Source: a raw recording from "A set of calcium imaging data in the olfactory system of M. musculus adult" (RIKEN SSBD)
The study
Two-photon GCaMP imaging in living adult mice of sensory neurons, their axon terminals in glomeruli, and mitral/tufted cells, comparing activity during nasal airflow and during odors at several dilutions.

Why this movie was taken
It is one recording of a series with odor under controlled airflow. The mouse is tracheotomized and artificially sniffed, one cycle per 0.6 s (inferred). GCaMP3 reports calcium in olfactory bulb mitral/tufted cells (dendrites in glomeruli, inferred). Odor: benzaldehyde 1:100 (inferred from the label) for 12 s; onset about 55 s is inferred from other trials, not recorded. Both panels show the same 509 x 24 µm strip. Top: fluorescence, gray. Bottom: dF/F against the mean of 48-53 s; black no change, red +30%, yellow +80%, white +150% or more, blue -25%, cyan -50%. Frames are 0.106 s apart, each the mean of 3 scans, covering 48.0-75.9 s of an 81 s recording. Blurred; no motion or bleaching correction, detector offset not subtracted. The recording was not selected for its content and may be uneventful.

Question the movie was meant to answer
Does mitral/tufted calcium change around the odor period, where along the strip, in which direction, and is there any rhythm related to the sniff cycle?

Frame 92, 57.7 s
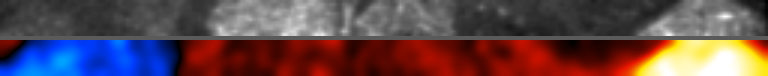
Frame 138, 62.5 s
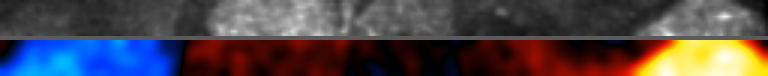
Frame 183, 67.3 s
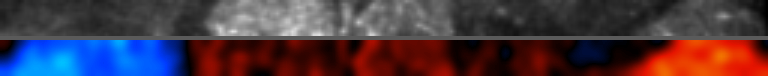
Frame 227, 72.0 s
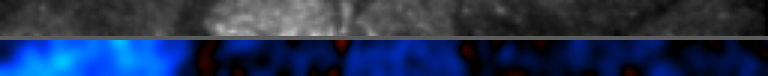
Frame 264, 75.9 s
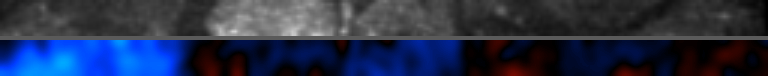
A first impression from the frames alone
One glomerulus fires on the first odor sniff, is silenced within about half a second, and stays silent long after odor. These tufts flare by about 45% at 55.3-55.5 s, cross baseline by 55.8 s, settle 25-30% below it, and almost lose a strong airflow pulse. They are still about 28% low at 75.9 s, when the far glomerulus has long returned to baseline. In this movie the early burst argues against purely inhibitory odor binding. The persistence argues against inhibition driven by the far glomerulus. Inference: depolarization block or desensitization of one receptor class by a high odor dose would abolish both odor and airflow input and recover slowly. Long-lasting inhibition from unseen glomeruli is the main alternative. An odor that erases a glomerulus's airflow response for many seconds would be a lasting form of contrast, not just a lack of response.

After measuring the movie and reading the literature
Odor first excites, then quiets one glomerulus
In one imaged field of a mouse brain, in 4 of 4 trials with strong benzaldehyde, one smell-processing unit gave a single burst on the first odor sniff, then dimmed, nearly lost its air-driven rhythm, and had only begun to recover about 9 seconds after the odor's inferred end.

What is untested comes first. No blank-air, lower-dose, sensory-axon or drug movie was available, so no cause is established. All counts come from one glomerulus in one field.

Before odor, the first glomerulus rises and falls with each artificial sniff, so airflow (or residual smell in it) drives its mitral/tufted dendrites. With benzaldehyde it gives one larger burst, drops below baseline within about half a second, and nearly loses its rhythm: 4 of 4 trials. In the main movie sniff amplitude falls from 0.196 to 0.008 and brightness stays 0.4-0.5 below baseline to the end.

Could the imaging make this? Frames average three scans over 0.106 s, too short to hide a 0.6 s rhythm. Blur cannot either, as all 36 blocks of the glomerulus burst and dim in every trial. Nothing is clipped to black, and the texture pattern persists while dim. The excerpt stops at 75.9 s, so full recovery is not seen; it is inferred from normal rhythm at the start of each trial.

Several measurements narrow the claim. The gap next door brightens with the burst, so part of the burst is diffuse, though texture rises 0.47-0.57 against 0.18-0.26 normally. The residual rhythm exceeds noise, and 10-14% returns by the end. Neighbouring domains also dip after odor, so this glomerulus looks like the extreme of a graded set. At offset, G3 shows an extra bump in 2 of 4 trials, too inconsistent to prove or exclude a valve effect.

I favour loss of sensory drive by adaptation or depolarization block (about 42%): it would remove odor and airflow responses together and recover slowly. Glutamate imaging links suppression to lost glutamate and shows dose-dependent adaptation (PMC8059884). Inhibition is nearly as likely (about 37%), because mitral/tufted suppression survived GABA-B block and vanished with glutamate blockers (PMC8578712). The first reader is right that direct inhibition by the far glomerulus fits poorly, and that the burst speaks against purely inhibitory binding; neither excludes unseen glomeruli or excitation from neighbours.

PMC8059884 is the nearest paper opened. What I did not find, in the passages read, is one burst followed by prolonged near-loss of the airflow rhythm. The likely source (Iwata et al. 2017) was unreadable and may plot these traces. The deciding test is axon imaging of this glomerulus across doses with blank air: rhythmic axons would mean inhibition; quiet axons would mean lost input or presynaptic inhibition.

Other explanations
1. Inhibition within the bulb, just after the first burst and long-lasting: about 37%. For: PMC8578712 and PMC11908152 favour it for mitral/tufted suppression. Against: it must outlast visible odor responses; the far glomerulus is near baseline by about 70-71 s while G1 is near -0.5. That argues only against direct drive from that glomerulus; unseen glomeruli or slow inhibitory cells remain.
2. Receptor-level inhibition, with the burst from circuit spread or an airflow step: about 13%. For: inhibition of mouse sensory neurons is reported (Inagaki 2020, cited in a check, not opened), and gap and surround rise with the burst. Against: burst carries G1's texture in 4 of 4 trials; dendrites excited by neighbours could still do that.
3. Valve or pressure step at odor switching adds to the burst: about 5% as its whole cause; does not explain the quiet period. The G3 bump at offset exceeds its earlier odor peaks in 2 of 4 trials (0.51 vs 0.44; 0.40 vs 0.33), is equal in 1 and below in 1; G2 and G1 show none. No clear switching effect, but blank air is needed.
4. Drift, focus or display: about 3%. Against: checks. A small local depth change is not strictly excluded, as no depth stack exists.

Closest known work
Nearest opened: PMC8059884 (passages). Same: transient, strongly adapting, suppressive and biphasic glutamate at mitral/tufted tufts (biphasic 3.5%, suppressive 7.2% of pairs), with calcium below baseline tied to lost glutamate. Differs, and left as new: near-loss of an airflow rhythm through 12 s of odor and about 9 s of clean air after one burst, not found in the passages read.
PMC8578712 (passages): suppressed mitral/tufted glomeruli, read as feedforward inhibition; burst then lasting quiet not described there.
PMC11908152 (passages): mitral/tufted glomeruli, benzaldehyde included, suppression growing with dose; awake; drop said not to be rapid adaptation.
PMC4585128 (passages): partial loss of later odor responses after 30 s odor, recovery over minutes, peripheral.
PMC7198493 (passages): burst then silence of sensory neurons; OMP knockout.
PMC7335155 (passages): mixture antagonism in sensory axons.
PMC3610170, PMC6597857 (passages): habituating responses; inhalation-linked suppression.
Lecoq 2009 (PMC6666444): refused, known only through citing papers. Economo 2016, Inagaki 2020, Iwata 2017: not opened.

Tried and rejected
Burst as pure out-of-focus glow: rejected (texture), though part is diffuse. Burst as an ordinary air pulse: rejected by size, though it falls near the expected sniff. Black clipping hiding the rhythm, saturation, repeated frames, sideways drift: rejected. Bleaching or focus loss: unlikely. Gap-subtracted levels (-0.9) exaggerate the drop, because the gap itself brightens during odor; not used as its size. Exponential fits to texture decay were degenerate and not used; raw decay constants of 0.28-0.49 s mean firing may have stopped before the second sniff. Sibling movie: refused.

